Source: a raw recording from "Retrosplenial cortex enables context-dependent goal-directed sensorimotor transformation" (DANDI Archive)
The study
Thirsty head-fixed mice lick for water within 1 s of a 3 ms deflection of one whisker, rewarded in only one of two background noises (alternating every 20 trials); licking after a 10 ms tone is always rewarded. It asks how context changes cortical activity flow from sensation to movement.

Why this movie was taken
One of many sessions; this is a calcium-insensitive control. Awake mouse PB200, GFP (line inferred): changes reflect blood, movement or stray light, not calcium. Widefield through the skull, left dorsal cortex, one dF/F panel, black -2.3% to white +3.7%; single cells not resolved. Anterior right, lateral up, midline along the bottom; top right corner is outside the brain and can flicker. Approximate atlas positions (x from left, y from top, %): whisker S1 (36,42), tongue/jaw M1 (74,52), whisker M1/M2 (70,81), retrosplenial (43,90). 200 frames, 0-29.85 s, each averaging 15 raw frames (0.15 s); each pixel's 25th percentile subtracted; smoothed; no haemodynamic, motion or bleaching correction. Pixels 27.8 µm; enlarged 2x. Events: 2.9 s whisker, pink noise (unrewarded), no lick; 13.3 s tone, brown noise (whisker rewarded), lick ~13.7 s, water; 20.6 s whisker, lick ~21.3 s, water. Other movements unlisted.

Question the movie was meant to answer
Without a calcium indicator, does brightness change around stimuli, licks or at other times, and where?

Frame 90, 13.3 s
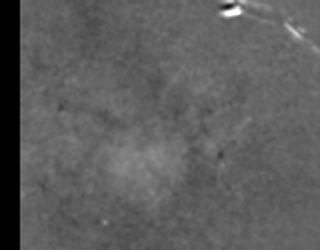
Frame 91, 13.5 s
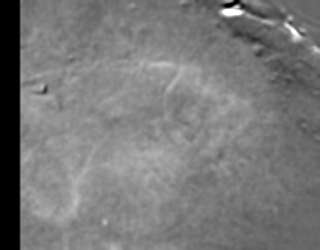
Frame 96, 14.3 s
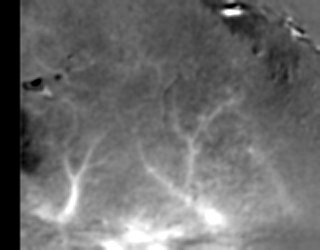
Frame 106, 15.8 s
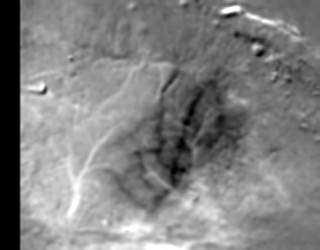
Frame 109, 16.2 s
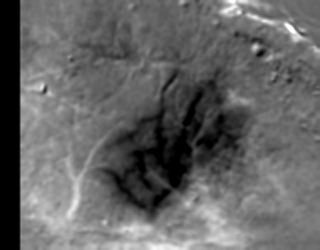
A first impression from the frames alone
One sharply bordered territory changes as a unit in both directions, with vessels along its edges. The same outline is mildly bright at 12.8 s, saturated dark at 17.1 s and dark again at 23.7-23.9 s, with a straight anteromedial edge and a medial apex each time. At 17.9-18.1 s the two dark arms of the V run along its medial borders and meet at the apex, while the bright curved and diagonal vessels lie at or near its anteromedial side. Diffuse neural activity would probably give a softer, more variable edge. A block with vessel-lined borders could be the supply domain of one arteriole meeting its neighbours near an arterial boundary zone. It could instead be the hindlimb/trunk map. The two readings differ for interpretation: a vascular domain would impose a false functional area on calcium movies.

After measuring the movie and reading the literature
Blood response fills limb cortex, not vascular block
In a mouse whose fluorescence cannot report nerve activity, a patch of probable limb cortex darkened twice within seconds of licking, surface vessels first and tissue next as blood flow would do, while the earlier 'bright' patch was made by the baseline subtraction and the patch edge did not reliably follow vessels.

First, what is missing: no limb tracking, sensory map, reflectance or vessel-type image exists for this mouse, so the cause of the patch outline cannot be tested directly.

GFP cannot report calcium, yet a patch medial and anterior to whisker cortex darkened in 2 of 2 post-lick events, by -1.69 and -0.89 relative to surround when compared with frames just before. Late outlines overlap with IoU 0.65-0.75.

The rest of the first reading is weaker. The bright patch at 12.8 s is a baseline offset: it sits unchanged through the quiet first 13 s and disappears with either of two other baselines. The same mouse's other session does show a real brightening (+0.42), so I reject bidirectional change only here. The darkness does not act as a unit: its centroid sweeps back and medially in 4 of 4 events from two sessions. The edge is 250-723 µm wide and looks hardest where half of the patch is clipped. Edge-vessel association is null in 8 of 9 tests and 0.054 after correction in the ninth. Early dark vessels are denser inside, but bright vessels are denser on the edge in 3 of 3 contours, which goes against me.

The best explanation is ordinary functional hyperaemia. Vessels darken before tissue in 4 of 4 events. My first measure used one threshold and favoured the deeper vessel signal; scaled to each signal's own trough, the vessels still lead by 0.62-1.19 s at half-depth. Calling them arteries is inference.

What sets the extent is less certain. At least one calcium patch overlaps this area beyond a shift null in 2 of 2 GCaMP mice, but only in 5 of 9 windows. Calcium brightness and later darkness match poorly in 2 of 3 events. The area darkened relative to surround in 9 of 10 windows from six movies, with the darkest point inside the patch in 8 of 10; one GCaMP mouse failed both times. The V-shaped outline recurs only within this mouse, where map and vessels are both fixed. I favour a limb/trunk activation map (about 55%), with a vascular domain still possible (about 20%).

The source paper's passages read do not discuss it. The nearest opened paper, PMC8802326, reports movement-evoked arterial dilation and blood-volume rise in forelimb/hindlimb cortex; PMC12119086 reports GFP dimming by haemodynamic occlusion. What remains is one more example, and a reminder that a percentile baseline can imprint a later dark event as a bright patch on quiet frames.

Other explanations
1. Arteriole supply domain or boundary zone as main determinant of the outline (about 20%). For: V-shaped arms and apex recur within the mouse; outlines differ between mice; bright vessels are denser on the edge than inside in 3 of 3 contours; GCaMP bright and dark shapes match poorly in 2 of 3 events. Against: 8 of 9 edge-vessel tests are null and the ninth is 0.054 corrected; the dark area sweeps rather than switching as a block; calcium patches of similar size and place occur in 2 of 2 GCaMP mice. Repeats within one mouse cannot separate map from vessels, since both are fixed.
2. Real bidirectional change. Rejected at 12.8 s in this movie. Not rejected in the other session, where a +0.42 brightening near 17 s is real against a local baseline but overlaps the main movie's dark contours only partly (IoU 0.36-0.54).
3. Movement or focus shift. Probably explains edge doublets, skull-edge flicker and bright midline/vessels at licks; unlikely for a 3-4 s dark tree filling with diffuse darkness (about 3%).
4. Display clipping. Explains the solid look near 17 s only; the 18.1 s and 23.7 s patches are unclipped.
5. Neural calcium: excluded by the GFP label if the inferred line is right.

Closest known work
Nearest, PMC8802326 (opened): even short movements drive arterial dilation and blood-volume rise in somatosensory cortex; its figure shows locomotion-triggered blood volume in the forelimb/hindlimb area. Same: region, sign, second-scale timing. Differs: reflectance with recorded locomotion, not GFP without limb tracking.
PMC12119086 (opened): GFP signals change with behaviour through haemodynamic occlusion, track vessel area and differ by area. Same: calcium-independent GFP dimming. Differs: passages read concern V1 and ACC.
PMC5003860 (opened): arteriolar dilation looks dark, capillary signal is blurred behind it, haemoglobin contaminates GCaMP. Same: mechanism.
PMC7556878, PMC11931294 (not opened; abstracts): locomotion-evoked arterial dilation; compartment responses including early decrease in large veins.
Left as new: only one more example, in GFP fluorescence, and the baseline-made bright patch.

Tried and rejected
- Bright phase at 12.8 s: removed by two re-referencings. In the other session a bright phase survived.
- Vessel-lined edge: 3,000 random placements per test; 8 of 9 null, but the null is broad, and it was not shown to detect a known vessel-lined contour, so a weak association is not excluded.
- Fixed-threshold vessel lead: biased by amplitude; replaced by trough-scaled and cross-correlation lags.
- Single-block behaviour: rejected by centroid track.
- Automatic contours were poor for PB201, the RD042 dark phase and the early other-session frame, where they hit the window edge or merged vessels; those IoU values are rough.
- Duplicate frames: none.
- Processing as a cause: percentile subtraction produced the bright patch; clipping exaggerated the 17 s edge; 0.15 s averaging and smoothing cannot create 3-4 s darkening, which survives as a change from pre-event frames. The raw file and the session 5th-percentile F0 were not examined.
- Literature searches for vascular-domain outlines gave nothing closer.

